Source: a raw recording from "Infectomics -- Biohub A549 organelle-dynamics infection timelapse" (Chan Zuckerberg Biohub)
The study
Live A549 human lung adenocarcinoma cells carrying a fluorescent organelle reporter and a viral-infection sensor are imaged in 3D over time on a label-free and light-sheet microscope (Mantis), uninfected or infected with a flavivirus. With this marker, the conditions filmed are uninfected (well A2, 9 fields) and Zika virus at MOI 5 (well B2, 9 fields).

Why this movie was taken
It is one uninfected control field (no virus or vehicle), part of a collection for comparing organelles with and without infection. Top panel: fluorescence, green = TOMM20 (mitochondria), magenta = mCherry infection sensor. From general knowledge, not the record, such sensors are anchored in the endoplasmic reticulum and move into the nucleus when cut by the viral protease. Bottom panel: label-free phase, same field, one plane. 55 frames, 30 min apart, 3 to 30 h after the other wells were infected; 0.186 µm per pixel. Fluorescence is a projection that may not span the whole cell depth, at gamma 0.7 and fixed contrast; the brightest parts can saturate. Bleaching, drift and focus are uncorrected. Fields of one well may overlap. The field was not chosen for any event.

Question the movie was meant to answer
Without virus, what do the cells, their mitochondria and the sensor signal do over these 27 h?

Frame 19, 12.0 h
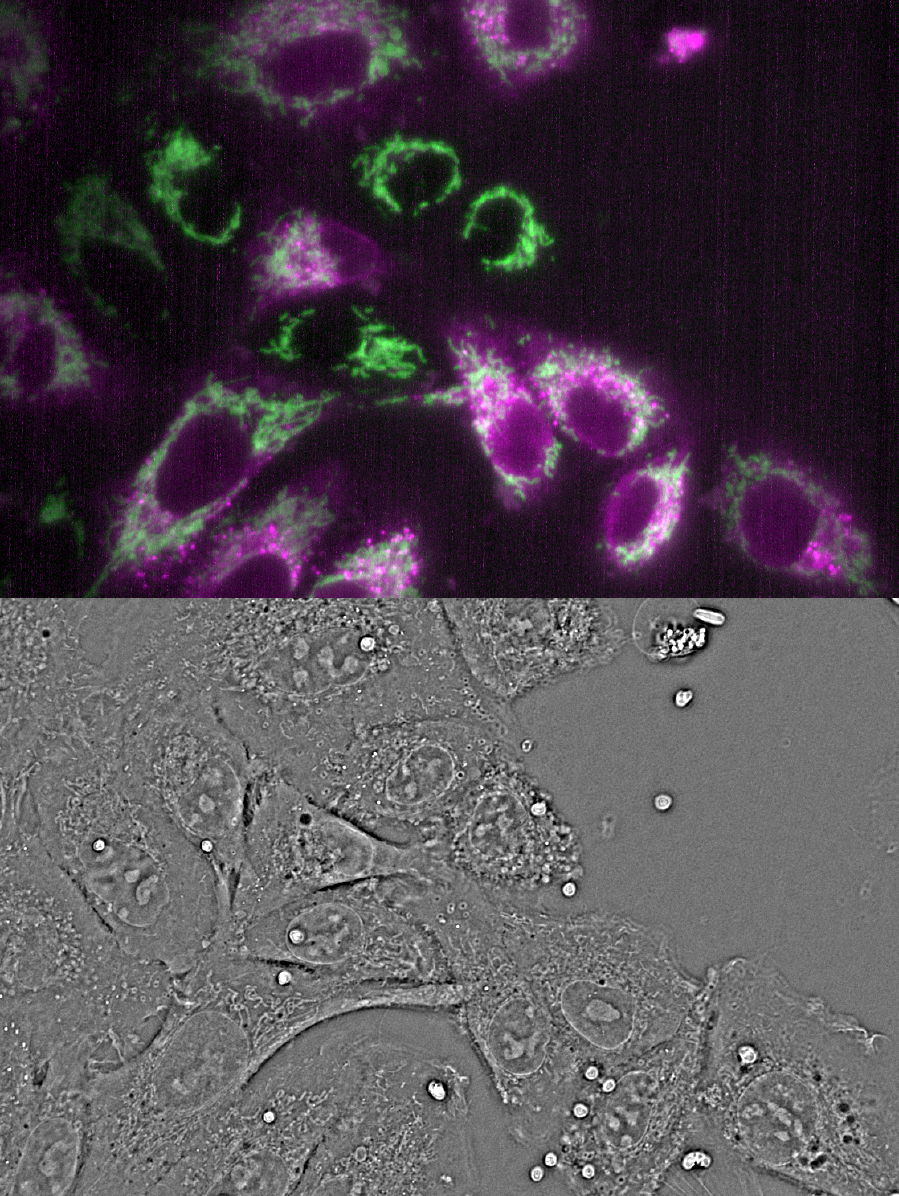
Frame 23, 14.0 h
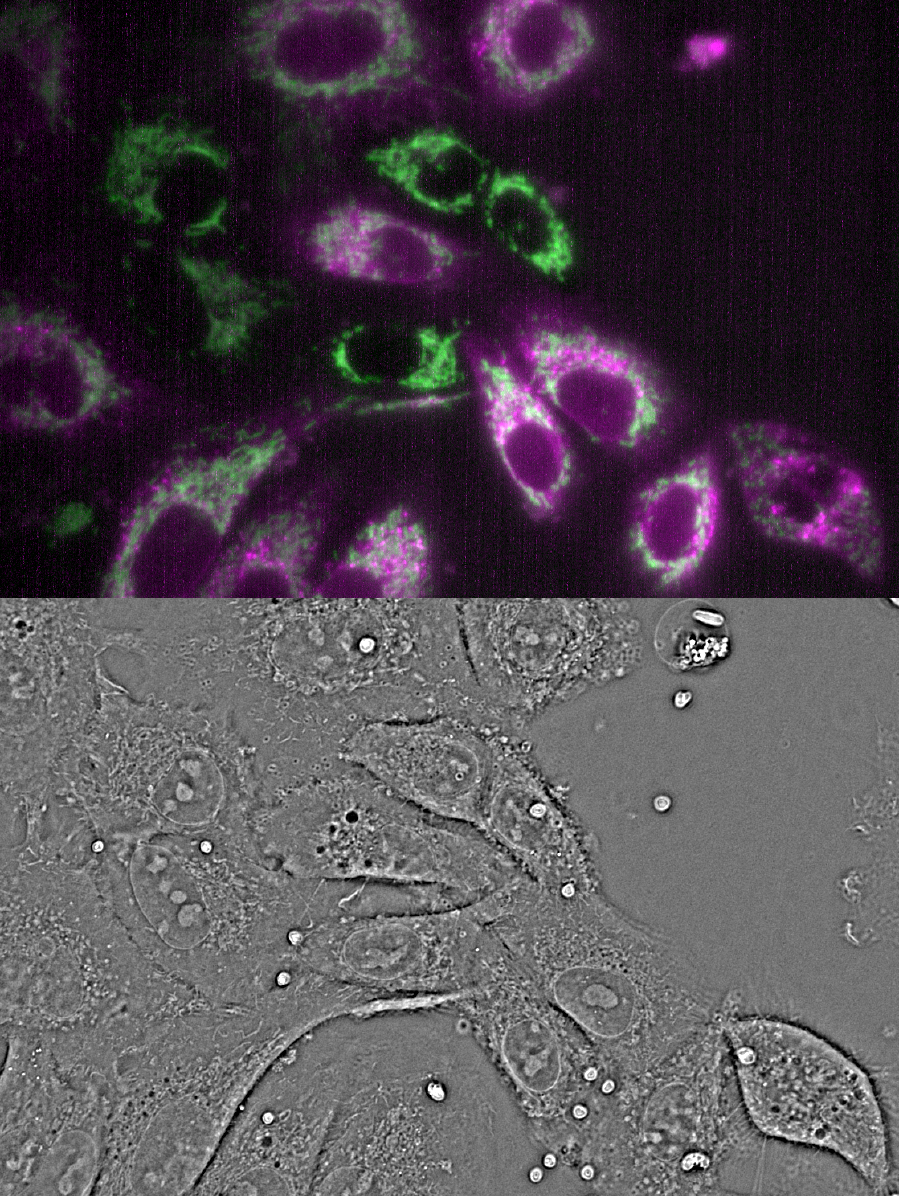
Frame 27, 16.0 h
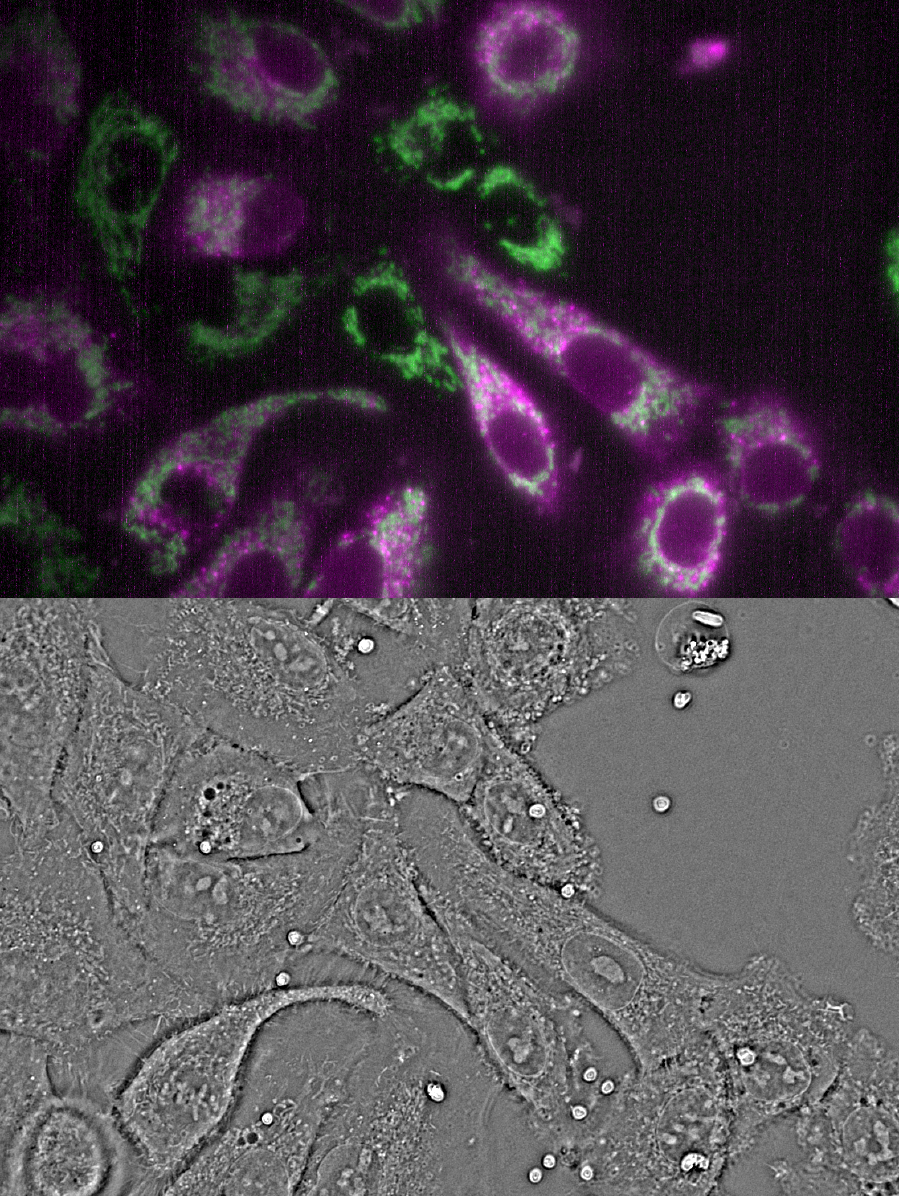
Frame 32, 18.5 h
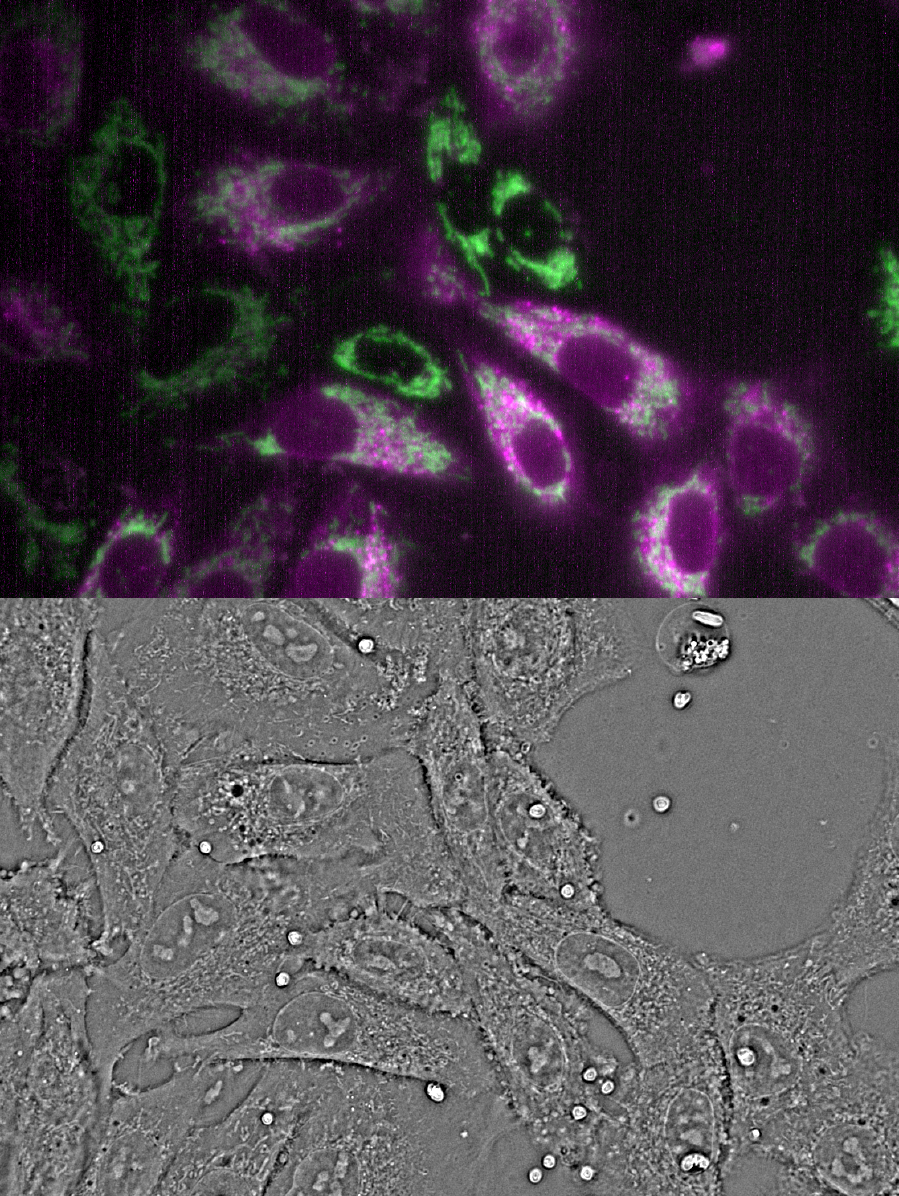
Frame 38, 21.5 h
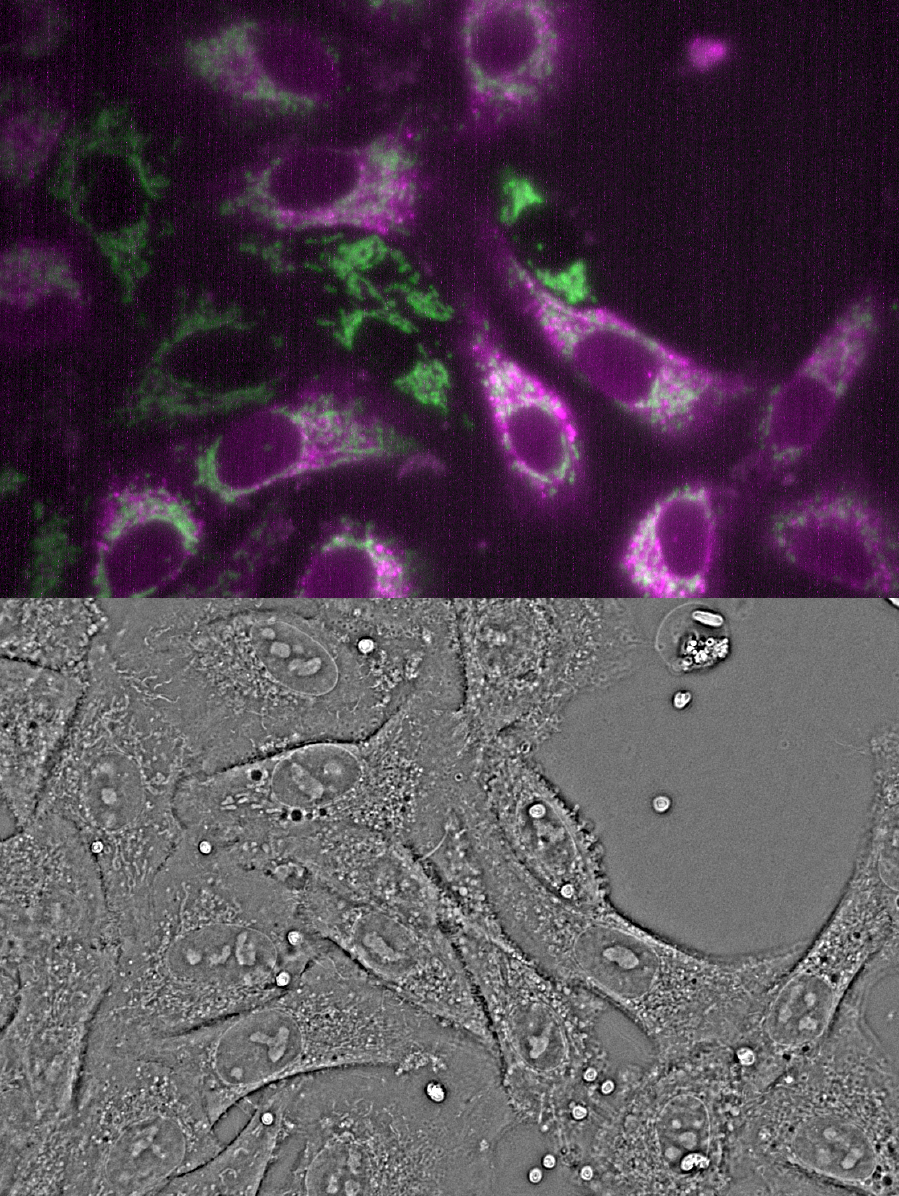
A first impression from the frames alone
A cell divides without withdrawing its process, and its daughters start with different organelle content and shape. At 16.0 to 16.5 h the cell splits into two bodies while a long process full of mitochondria remains. One daughter keeps this process and crawls along it by 17.5 to 18.5 h; the other begins as a compact body with sensor puncta massed at its centre and little visible TOMM20. Most other cells here round almost fully. In other elongated cells, division without full rounding has been reported to pass shape and asymmetry to the daughters. Here, the retained process may act as a memory of polarity and leave mitochondria out of equal sharing. The compact daughter shows TOMM20 later, so some of the difference may come from its height in a limited projection.

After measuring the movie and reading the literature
A cell divides while keeping one long arm
One uninfected lung cancer cell kept a long mitochondria-filled arm while it divided and one daughter took the arm, but the daughters' mitochondria were not clearly more unequal than after ordinary rounded divisions, and the daughter with the arm crawled along it only briefly before turning back.

The test that would settle unequal sharing, full-volume TOMM20 in both daughters, cannot be run on this projection. The comparison that could be run did not favour it: sisters of three rounded mothers in the same movie gave TOMM20 ratios of 1.2 to 1.5, close to the 1.3 to 1.7 of this pair once flattened.

What is seen, in one cell, is a division without full rounding. At 15.5 h an elongated A549 cell was flat with no clear nucleoli. At 16.0 h condensed chromosomes lay in a tapering body that ran into a long arm packed with mitochondria. At 16.5 h two bodies were joined by a bridge and the upper daughter owned the arm. The arm is the mother's at these times. A more distant part had already gone by 15.5 h, so the arm was not wholly kept.

At separation the daughter with the arm had 2.2 times its sister's TOMM20 signal and 1.4 times its sensor signal; without the arm the TOMM20 ratio was 1.3. The sister had a clear mitochondrial shell, and sensor puncta gathered in both. Limited projection depth could have produced much of the difference. About 40% of the signal vanished at mitosis and returned as cells flattened, while a bright neighbouring component stayed steady. The sister is also cut by the field edge, and no opened field recovers the missing part.

Polarity memory gets little support. The daughter moved along the arm until about 18 to 18.5 h, then its nucleus came back 11 µm by 20.5 h. The arm lies on the axis along which sisters separate, so the first move is expected anyway. Cause, adhesion and fate were not tested.

Incompletely rounded mitoses appear by eye in four of four other uninfected fields. An arm kept through division has at most one further candidate, not verified. All fields share one well, and the claim is not extended to A549 cells in general.

The archive record does not discuss this. The nearest paper opened, PMC7619237, shows elongated endothelial and neural crest cells that evade rounding, keep their shape and divide unequally; PMC7614879 describes respreading into the mother's footprint. What is left as new is one example with mitochondria in a retained arm, in a different cell type. It is a mostly ordinary event and a modest lead for full-volume work.

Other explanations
1. Projection depth and the field edge produce most of the early TOMM20 difference. Contributes, about 85%; enough alone, about 60%. For: about 40% signal loss at mitosis with recovery; B cut by the edge; ratio narrows as the cells flatten; rounded sisters also look unequal just after division, 1.5 falling to 1.2. Against: the arm really is present in A alone and holds 39% of its signal.

2. True lasting inequality in mitochondria due to the arm. About 20%. For: late ratio still above 1 in every frame 36-41. Against: range overlaps rounded divisions; n=1; B still touches the edge in frames 36-40.

3. The arm directs the daughter (polarity memory). About 12%. For: A spreads along it for about 1.5-2 h. Against: it reverses; separation along the spindle axis predicts the same first move.

4. The arm belongs to a neighbour. Below 5% at frames 27-28, where it is continuous with the cell; uncertain for the far strand in frames 23-25.

5. Full rounding of the body between frames was missed (30 min spacing). About 10%.

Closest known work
Nearest: PMC7619237 (opened, passages read; figures not viewed). Same: elongated protrusive cells keep their process in mitosis and give unequal daughters, set by front-rear asymmetry and nuclear position. Differs: endothelial, neural crest and neural progenitor cells; endothelial cells in ordinary 2D culture rounded unless myosin was inhibited; follows size, VEGFR-2 and Rab4 endosomes. Its discussion leaves open whether other polarised organelles do this. Left as new: only the cell type and the mitochondrial label in a retained arm, in one cell.

PMC4872764 (opened): cancer cells divide elongated in 3D collagen; most withdraw protrusions; it cites 3T3 cells in fibrin that keep long protrusions with rounded bodies. Differs: 3D, no mitochondria.

PMC7614879 (opened): daughters respread along retraction fibres into the mother's footprint. Differs: thin fibres, MCF10A cells.

PMC12706016 (abstract opening only): unequal mitochondrial segregation linked to fate in chick neural progenitors. Differs: tissue, no retained process.

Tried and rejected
Finding B's missing part in another field: no overlap found (fluorescence strips 0.45-0.62 against 0.89 for adjacent frames). Phase strip test was dominated by fixed specks and its control failed. Nuclear area was patchy after frame 36. TOMM20 sums after frame 42, and at frame 35 for B, merge with neighbours. In the control divisions, frames with merged components were not used. Enlarged views of other movies showed no picture because the quota was spent, so the survey of other fields rests on small phase frames.

